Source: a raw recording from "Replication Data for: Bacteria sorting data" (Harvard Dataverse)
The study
Group A Streptococcus is carried by flow through a deterministic lateral displacement (DLD) device, a microfluidic pillar array that sorts particles by effective size. The deposit holds the videos and images of bacteria in device 1 and in batch; the collection concerns the role of shape in such sorting.

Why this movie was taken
It is one of several short clips of passages along pillar rows, cropped by the authors to about two rows, probably in the section with the first critical diameter. Large fixed circles are pillars; small moving objects are inferred to be bacteria or clusters. Flow runs left to right. The species is non-motile, so movement is passive; viability is not recorded. Top: transmitted light, probably brightfield, unlabelled. Bottom: the same frames, lightly smoothed, with static background and pillar vibration subtracted; mid-grey is no change, dark and bright are optical contrast, faint pillar outlines are artefacts. Every clip frame is shown (245). Frame interval, flow rate, strain and scale are unknown; 40X per the file name. No stimulus is recorded. The source is JPEG-compressed.

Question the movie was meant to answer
What path do the bacteria or clusters take relative to the pillar rows as flow carries them through?

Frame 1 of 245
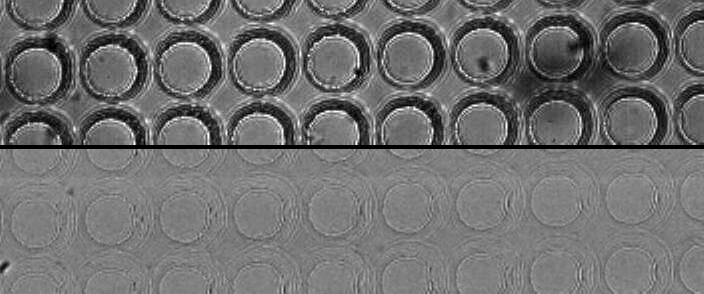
Group A Streptococcus is a non-motile coccus that divides repeatedly in one plane, so daughter cells often stay joined as pairs or chains. Here the flow alone carries the cells, left to right, through a pillar array whose rows are tilted slightly to the stream. In other DLD work, a particle smaller than the critical size follows its streamline and periodically slips between pillars into the next lane (zigzag). A larger one is pushed out of the stream hugging each pillar and bumps along the tilted row. For a chain, effective size is less simple: aligned with flow it may act like its width, while tumbling could expose its length. The movie asks which path each cell or cluster takes.

At this moment the array is nearly empty. One dark, elongated object is entering at the upstream edge, in the lane between the middle and lower rows, oblique to the lane. It is probably a short streptococcal chain or cluster, though individual cocci are not resolved. A fainter speck beside the first middle-row pillar might be another small particle. Dark patches on and between the downstream pillars disappear in the subtracted view, so they are stationary material rather than travelling bacteria. One frame cannot yet distinguish bumping from zigzag.

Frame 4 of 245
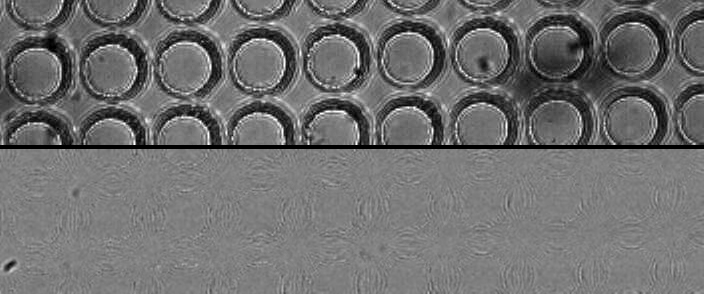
Flow is carrying both objects downstream at much the same slow pace, each advancing by only a small fraction of the pillar spacing, as expected for passive particles in a viscous stream. The darker one has now fully entered and is roughly twice as long as it is wide, which fits a streptococcal pair or short chain. It keeps its oblique tilt at the upstream shoulder of the first lower-row pillar, probably because the stream bends up and around the pillar there, so no tumbling is evident yet.

The faint speck is confirmed as a moving particle: it drifts downstream across the mouth of the gap between the first two middle-row pillars, edging slightly toward the gap. It may be a single coccus or small pair, though sitting out of focus would also make it faint. Whether it slips through the gap (zigzag) or passes over the second pillar (bump) is still undecided.

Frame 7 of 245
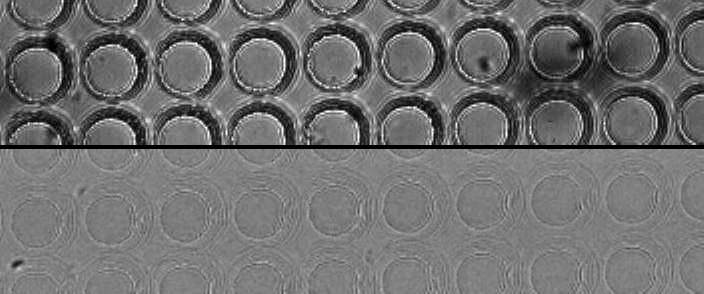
The dark chain or cluster is starting to turn as the stream carries it over the upstream shoulder of the first lower-row pillar. Its long axis lies at a shallower angle to the lane than before, and it has advanced by about a tenth of a pillar spacing. The probable cause is shear: fluid near the pillar is slower than in mid-lane, so flow exerts a torque that turns an elongated body toward the local streamlines. This is partial realignment, not a full tumble, and the cluster remains above the pillar.

The fainter particle has crossed most of the gap mouth and now rises slightly toward the upstream shoulder of the second middle-row pillar, so the earlier drift into the gap has not continued. It therefore seems set to pass over that pillar. That does not yet establish bumping, because in DLD arrays a zigzagging particle also stays in its lane past several pillars between crossings.

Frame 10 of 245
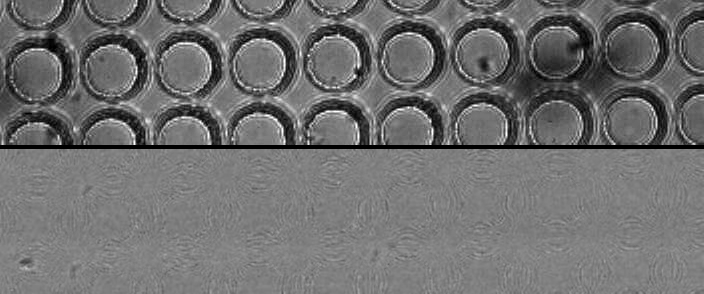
Flow is carrying the dark chain or cluster almost to the crest of the first lower-row pillar, and its long axis now lies nearly along the lane. It has moved roughly another tenth of a pillar spacing while rising only slightly. That continues the shear-driven alignment suggested earlier, and it would present the cluster's narrow side to the pillar rather than its length. Its lower contrast here probably comes from the pillar's dark rim, or a small change in focus, not from loss of cells.

The fainter particle keeps climbing onto the upstream shoulder of the second middle-row pillar, supporting passage over it. It now advances more slowly than the cluster, probably because it lies in slower fluid near the pillar, though its depth in the channel could also matter. Neither object has changed lanes.

Other very faint marks lie near gaps in the lower row, including one between the fifth and sixth pillars, but they are too weak to call bacteria yet.

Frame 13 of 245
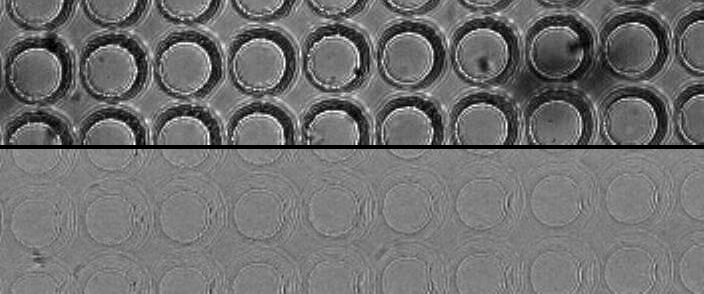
Flow has brought the dark chain or cluster to the crest of the first lower-row pillar, where the lane is narrowest. It advanced by nearly a fifth of a pillar spacing, about half as much again as in the last interval, probably because the stream speeds up through the constriction. Its orientation can no longer be read, since residual pillar-edge lines cut across it. The decisive point comes next, when it either dips into the gap beyond this pillar or stays above the row.

The fainter particle creeps at roughly half that pace up the shoulder of the second middle-row pillar. Its long axis now lies more nearly parallel to the pillar surface, so this second elongated body also seems to turn with the local streamlines.

The mark between the fifth and sixth lower-row pillars is real and is probably two bodies side by side: the one nearer the row stands oblique at the sixth pillar's upstream shoulder, and the other drifts just ahead of it. No lane change has occurred.

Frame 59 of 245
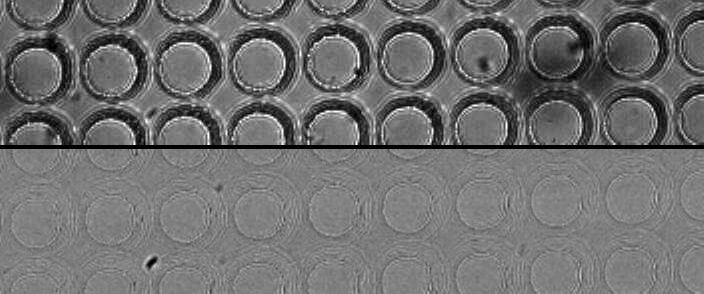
The stream has carried the dark chain or cluster past two lower-row pillars without a lane change. It passed above the first gap and the second pillar's crest, and now lies obliquely at the mouth of the second gap, near the third pillar's upstream shoulder. So the first possible crossing ended without one.

The cluster has also turned clockwise, and did so twice. At the first gap, around frame 22, it stood upright across the lane and then leaned forward; leaving the second crest it tilted down the pillar's far side, stood steeply again and looked short, then leaned toward the third pillar. Faster flow in mid-lane than beside the row would produce that sense of rotation, probably a Jeffery-like tumble, perhaps partly out of plane. At both gaps it slowed and dipped slightly where the lane widens.

The fainter particle is now at the third gap of the middle row, just short of the fourth pillar, and a third body is at the seventh gap of the lower row; both kept their lanes. This fits bumping, but if flow parallels the long axis of the field, the row tilt of about one in twenty-four implies zigzag crossings only about every two dozen pillars.

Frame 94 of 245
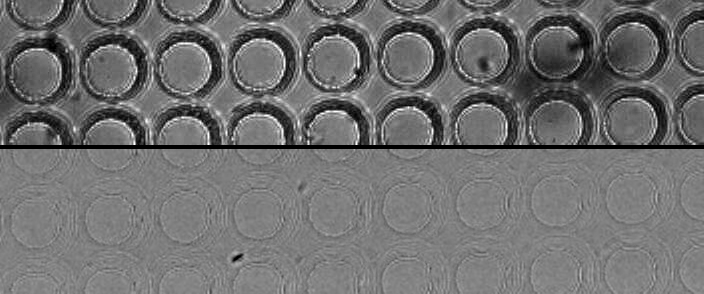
The stream has carried the dark chain or cluster over the third lower-row pillar and past the third gap, to the upstream shoulder of the fourth, again without a lane change. It slowed and stood almost upright at the gap mouth, then turned clockwise and leaned forward as it sped up toward the next pillar, repeating its posture at the earlier gaps. Its rotation therefore seems tied to the pillar spacing, perhaps half a turn per pillar, as alternating shear near pillars and weaker shear at gaps would produce. Effective size would then vary within each step.

The fainter middle-row particle has passed the fourth pillar and shows a similar turn at the next gap, which supports an elongated pair or short chain. Two still fainter bodies lie ahead of the dark cluster in the same lane, one by about a third of a spacing and one by a little under a spacing, and both move on without crossing. All four advanced between one and about one and a quarter spacings. This remains compatible with bumping, but also with a zigzag path between widely spaced crossings.

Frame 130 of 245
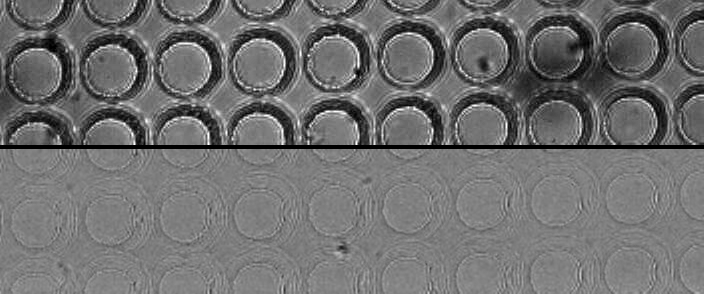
The stream has carried the dark chain or cluster over the fourth lower-row pillar and the fourth gap without a crossing, and it is now just past the fifth crest. At the fourth gap the cluster again stood steeply across the lane, then leaned forward and lay nearly along the flow at the pillar. That repeat strengthens the case that its turning is set by pillar spacing. Its pace rose about two and a half times between gap and crest, as expected where fluid squeezes through a constriction. Its broken outline now comes from pillar-edge lines, not dispersal of cells.

The cluster advanced about 1.4 spacings, having crossed two fast constrictions, while the fainter middle-row particle passed only the fifth pillar and gained less than one. In its own lane the cluster drew level with the nearer faint body at the fourth gap, passing on the mid-lane side of it, and a faint body now trails just behind, so it has probably overtaken that body without picking it up. The second faint body still leads, by about half a spacing instead of most of one. Two very faint marks near the first gaps upstream may be newly arriving bacteria. Bumping remains plausible, but five pillars without a crossing still cannot exclude a long-period zigzag.

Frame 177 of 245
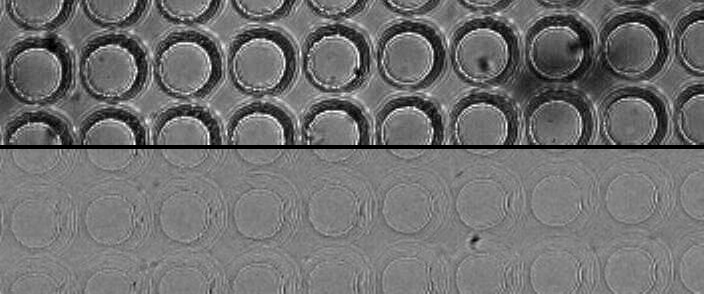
The stream has carried the dark chain or cluster over the sixth lower-row pillar and past the sixth gap without a lane change, and it is now climbing toward the seventh crest. At the fifth gap it turned as before. Approaching through the sixth it tilted backward and swung clockwise more slowly, reaching upright only beyond the middle of the gap, then leaned forward as its pace roughly doubled toward the constriction. The repeat shows the rotation directly and fits a shear-driven tumble, but the later turn suggests its timing against the pillars can slip. Its compact dark outline also confirms that it stayed intact.

The cluster gained about 1.8 spacings and the fainter middle-row particle about 1.3, so the two differ in speed, probably because of their distance from the pillars or channel floor. The faint body the cluster passed now trails it by nearly half a spacing, and another still leads it by a similar distance. The upstream marks each advanced about one spacing, confirming them as particles in transit. Six gaps without a crossing fit bumping, but a long-period zigzag remains possible.

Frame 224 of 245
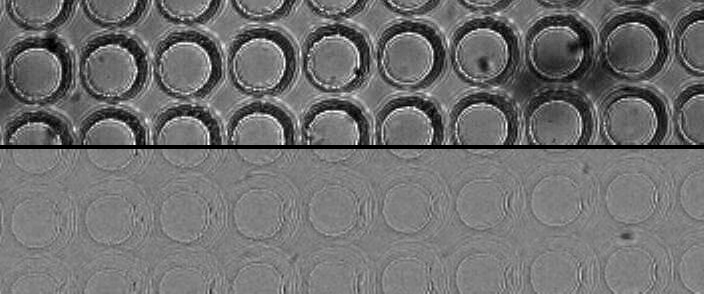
The stream has carried the dark chain or cluster over the seventh and eighth lower-row pillars and almost to the ninth crest, a gain of about two spacings without a lane change. At the seventh gap the earlier pattern broke: the cluster did not stand up, but stayed within about twenty degrees of the flow right through the gap while its contrast faded, probably because it moved out of focus. It turned only after the eighth crest, standing nearly upright at the eighth gap with a shorter outline, then leaned forward as its pace more than doubled into the constriction. So the tumble is not reset at every pillar, and it is probably partly out of plane.

The cluster has risen about as much as the tilted row itself, keeping similar clearance at the seventh and ninth pillars. That favours bumping, since a zigzagging particle should draw closer to the row at each step. With a tilt of about one in twenty-four, however, eight uncrossed gaps may be about a third of a zigzag period.

The fainter middle-row particle gained about 1.7 spacings and stands steeply at the eighth gap, still above its row at the same distance as before. Of the upstream particles, the leading lower-row one gained about two spacings and the middle-row one about one and a quarter, neither visibly crossing.

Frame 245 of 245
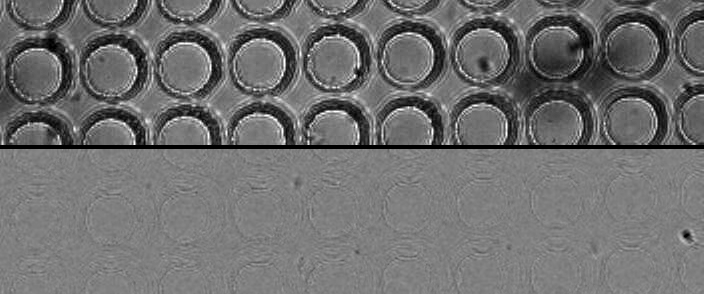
The stream has carried the dark chain or cluster over the ninth lower-row pillar and past the ninth gap, to the upstream shoulder of the tenth, without a crossing. It came off the crest quickly, dipped slightly and slowed to less than half that pace, then rose again toward the tenth pillar. It tilted backward down the far side to about forty-five degrees and then almost stopped turning, crossing the whole gap as a compact, intact outline without standing up or leaning forward. With the seventh gap, this is the second place where the half-turn failed: rotation follows the spacing only loosely, perhaps with some out-of-plane turning.

The fainter middle-row particle leaned forward and climbed onto the ninth pillar's shoulder before fading against its rim. Another faint body, probably the one overtaken, sits lower in the eighth lower-row gap mouth, and a longer faint one stands upright a little deeper in the fourth gap mouth; both routes are undecided. Several faint upstream bodies also move on.

Overall, the cluster passed nine gaps above its row. This favours bumping but cannot exclude a longer zigzag.

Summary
Group A Streptococcus cannot swim, so the stream sets each cell's speed, and the stream, pillars and cell shape together set its path. An elongated body, probably a pair or short chain, entered above the lower row at frame 1. It had passed two pillars by frame 59, nearly seven by frame 177 and nine by frame 245, always above the row. Its pace rose about two- to threefold from each gap to the next constriction. At the first five gaps it stood steeply across the lane and then leaned forward, about half a clockwise turn per pillar. The turn came late at the sixth gap, failed at the seventh, returned at the eighth and stalled at the ninth, so shear near the pillars probably drives it without a strict reset. The body remained intact, with no visible break-up or sticking. A fainter middle-row particle behaved similarly until it faded at the ninth pillar. Other faint bodies passed at intervals; at the fourth lower-row gap, several came near frames 93, 107, 170 and 226, around the dark cluster's passage near frame 114.

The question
Partly answered. The dark cluster follows a bumping-like path: it passed nine successive gaps above the lower row, and its clearance at the pillar crests stayed the same to within a few hundredths of a pillar spacing. The rows tilt about one in twenty-four, so if the stream runs along the field, a streamline follower should have moved more than a third of the way through its cycle and come visibly closer to the row. That favours bumping and agrees with the authors' label "displaced". It is not proved, because the flow direction was not measured and nine gaps is less than half a zigzag period. The faint bodies that could be followed also ran parallel to their rows, one over eight gaps, and none was seen passing between pillars. So the clip offers no zigzagging comparison and cannot show that size or shape separates the cluster from the others.

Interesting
First, the cluster's tumble follows the pillar spacing at some gaps and slips at others. Its effective size may therefore depend on its posture at each pillar. If the bright pillar outlines mark the walls, a standard formula (critical diameter 1.4 times gap times tilt to the power 0.48; PMC8951003) gives about nine hundredths of a spacing, between the cluster's apparent width (about seven) and length (about sixteen). Posture could then decide the path. I am confident about the turning, much less about this estimate. Tracking angle against pillar position for single cocci, pairs and longer chains would test it.

Second, the dark cluster ran slightly farther from the lower row than most faint bodies in that lane, at the fourth gap and elsewhere. Larger cell groups may be pushed farther out, but depth and blur could shift apparent position, and the faint middle-row particle kept nearly the same distance from its own row. Confidence is low; compare many passages, with focus stacks and chain length measured by fluorescence.

Third, the cluster travelled about a quarter faster than the middle-row particle and probably overtook one faint body at the fourth and fifth pillars without joining it. Another faint body, closer to the row, kept nearly the cluster's pace, so distance from the row alone does not set speed. Cells may travel at different depths, or surface drag may slow some. Confidence in the speed difference is good, in its cause low. Three-dimensional tracking alongside tracer beads would separate these.

